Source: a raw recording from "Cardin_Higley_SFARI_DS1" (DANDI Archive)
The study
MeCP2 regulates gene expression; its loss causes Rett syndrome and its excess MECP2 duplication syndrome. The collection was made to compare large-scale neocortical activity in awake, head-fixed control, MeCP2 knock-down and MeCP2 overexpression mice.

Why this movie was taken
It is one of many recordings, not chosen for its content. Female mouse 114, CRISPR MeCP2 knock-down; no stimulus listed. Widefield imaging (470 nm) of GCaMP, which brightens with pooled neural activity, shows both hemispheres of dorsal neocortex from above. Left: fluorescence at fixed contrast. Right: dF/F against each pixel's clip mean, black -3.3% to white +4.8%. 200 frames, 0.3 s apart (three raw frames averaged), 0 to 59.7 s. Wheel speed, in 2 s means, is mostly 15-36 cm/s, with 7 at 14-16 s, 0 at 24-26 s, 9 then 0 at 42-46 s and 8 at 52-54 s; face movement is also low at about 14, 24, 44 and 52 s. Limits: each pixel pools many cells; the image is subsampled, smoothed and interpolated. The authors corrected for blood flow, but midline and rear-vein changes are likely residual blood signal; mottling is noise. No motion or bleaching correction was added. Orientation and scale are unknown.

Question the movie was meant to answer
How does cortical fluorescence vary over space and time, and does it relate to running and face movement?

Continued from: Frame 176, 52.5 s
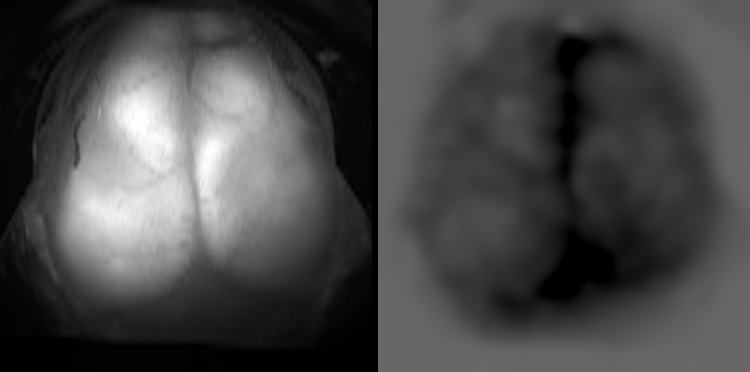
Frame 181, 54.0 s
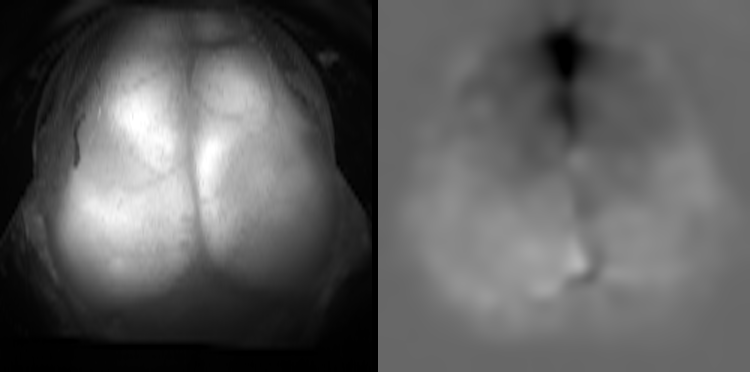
The cortex completes another dip and rebound with slowing, and its neural part is clearer once the vessels clear. The broad darkness halves between 52.8 and 53.1 s, as the saturated rear confluence clears in the same step. This supports a venous pressure pulse as the main cause of that fall; the frontal sinus stays dark.

What remains is weaker and more regional: a posterior, probably visual, patch stays low at 53.1-53.4 s, mainly in one hemisphere, and by 53.7 s the paired central, probably sensorimotor, patches dim along with frontal cortex. They stood out in the earlier slowing dips too, so reduced movement-related and arousal-linked drive is plausible, although here they are faint and brief.

At 54.0 s posterior and lateral cortex rises about 1% above average on both sides while central cortex reaches only its average and frontal cortex stays below, as in earlier rebounds. Returning thalamocortical drive as running resumes may contribute. However, the rise takes one 0.3 s step, and the still-dark frontal sinus beside a mixed bright-and-dark confluence suggests that blood shifts add to the front-to-rear contrast.

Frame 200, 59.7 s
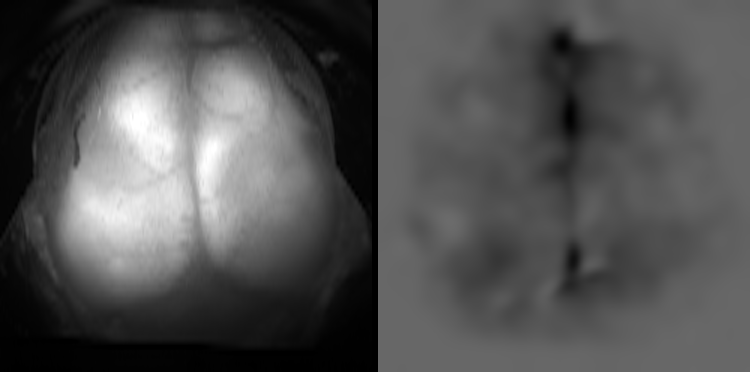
The restart again raises activity across both hemispheres, this time for longer, but the cortex still fluctuates while the wheel record shows running. Central and frontal areas have caught up with posterior cortex by 54.9 s, and most cortex remains above average at 55.8 s although the rear confluence is saturated dark. That mismatch favours returning arousal-linked or thalamocortical drive over a vascular cause. By 57.0 s frontal-lateral cortex is below average on both sides; activity then recovers, and at 58.5-58.8 s central cortex on both sides peaks at about 2% above average, ahead of posterior cortex.

The clip ends in another broad dip at 59.7 s, including posterior, probably visual, patches, in a bin with slower running and a quieter face. The rear confluence is saturated dark at 59.1 s, before cortex falls below average, so blood absorption probably contributes.

Overall, frontal and central cortex track running speed across the minute: central cortex averages about 1.2% below its mean in the slowest bins and 0.3% above it in the fastest, while lateral cortex hardly follows. A deep dip at 33.3 s without slowing shows that movement modulates cortical state without setting it alone; without a controlled comparison, none of this can be assigned to MeCP2 loss.

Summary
Neurons across both hemispheres carry GCaMP, so each pixel pools local activity that thalamic input, callosal links and arousal-related neuromodulators can shift together. In this running mouse, the cortex held no steady level: both hemispheres repeatedly dipped and rebounded, often within one to two seconds and by 1-3%. Dips accompanied all the slowest periods (about 14-15, 24-26, 43-46 and 52-54 s) and a partial slowing at 30-32 s, often settling into paired central, probably sensorimotor, patches. Rebounds followed at 15.6, 27.0, 31.5, 47.1 and 54.0 s, several with posterior, probably visual, cortex ahead of central cortex. Some swings occurred in ordinary running, notably a surge at 19.8 s and dips at 3.0, 28.5 and 33.3 s; the deepest dip, at 39.6 s, came with slower running and a quieter face. The midline sinus and rear confluence produced many of the strongest changes, sometimes with the cortex and sometimes against it. Residual blood signal therefore probably inflated many swings, including the largest surge, at 47.4-47.7 s. Surface vessels barely moved, so sideways brain displacement is an unlikely cause, though tilt was not tested.

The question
Largely yes within this clip. Cortical fluorescence varies mainly as broad, bilateral swings over about a second, with weaker regional patterns. Across the 2 s bins, frontal and central cortex follow wheel speed (correlations about 0.9 and 0.8), posterior cortex weakly (0.4) and lateral cortex hardly at all (0.1). Central cortex averages -1.2% in bins at or below 9 cm/s, -0.2% at 11-18 cm/s and +0.3% above that. Face movement gives nearly the same answer because it rises and falls with the wheel. The frontal midline sinus follows speed as closely, so blood confounds the frontal link; central cortex keeps a weaker relation (0.6) once the sinus is allowed for. Movement does not set the level alone, because the 33.3 s dip and 19.8 s surge came without a slow bin. Two-second bins cannot show which came first. In another clip of this mouse, with almost continuous running, only frontal midline cortex kept the link. A control mouse that nearly stopped showed the same dark frontal sinus and paired central patches, so the pattern is not evidence of a MeCP2 effect.

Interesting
First, central cortex recovers after lateral or posterior cortex in several rebounds (15.0-15.3, 26.4-27.0, 40.5-40.8, 45.0-46.8, 54.0 s). In other mice, running depolarises limb motor cortex steadily but primary visual cortex only briefly at onset (PMC5883328), so the central patches may be limb sensorimotor cortex following movement itself. Confidence is moderate for the pattern and low for the cause. Aligning many run onsets to full-rate wheel and face traces, with a mapped atlas and GFP controls, would test it.

Second, posterior activity is sometimes one-sided: one patch outlasts a broad rise at 35.4 s, and the same side stays highest until 48.6 s while the neighbouring confluence flips to dark. This may be local visual or eye-movement drive. Confidence is low to moderate; retinotopic mapping, eye tracking and two-photon imaging could check it.

Third, the rear confluence darkens strongly before nearby cortex falls below average at 27.3, 38.7, 51.9 and 59.1 s, while front and rear change oppositely at 21.9 s. Movement may move blood in and out of the large veins; in other mice, midline draining veins lose blood volume at the start of locomotion (PMC11931294). Confidence is moderate that this is non-neuronal; raw reflectance, motion tracking and venous pressure recordings would separate the causes.

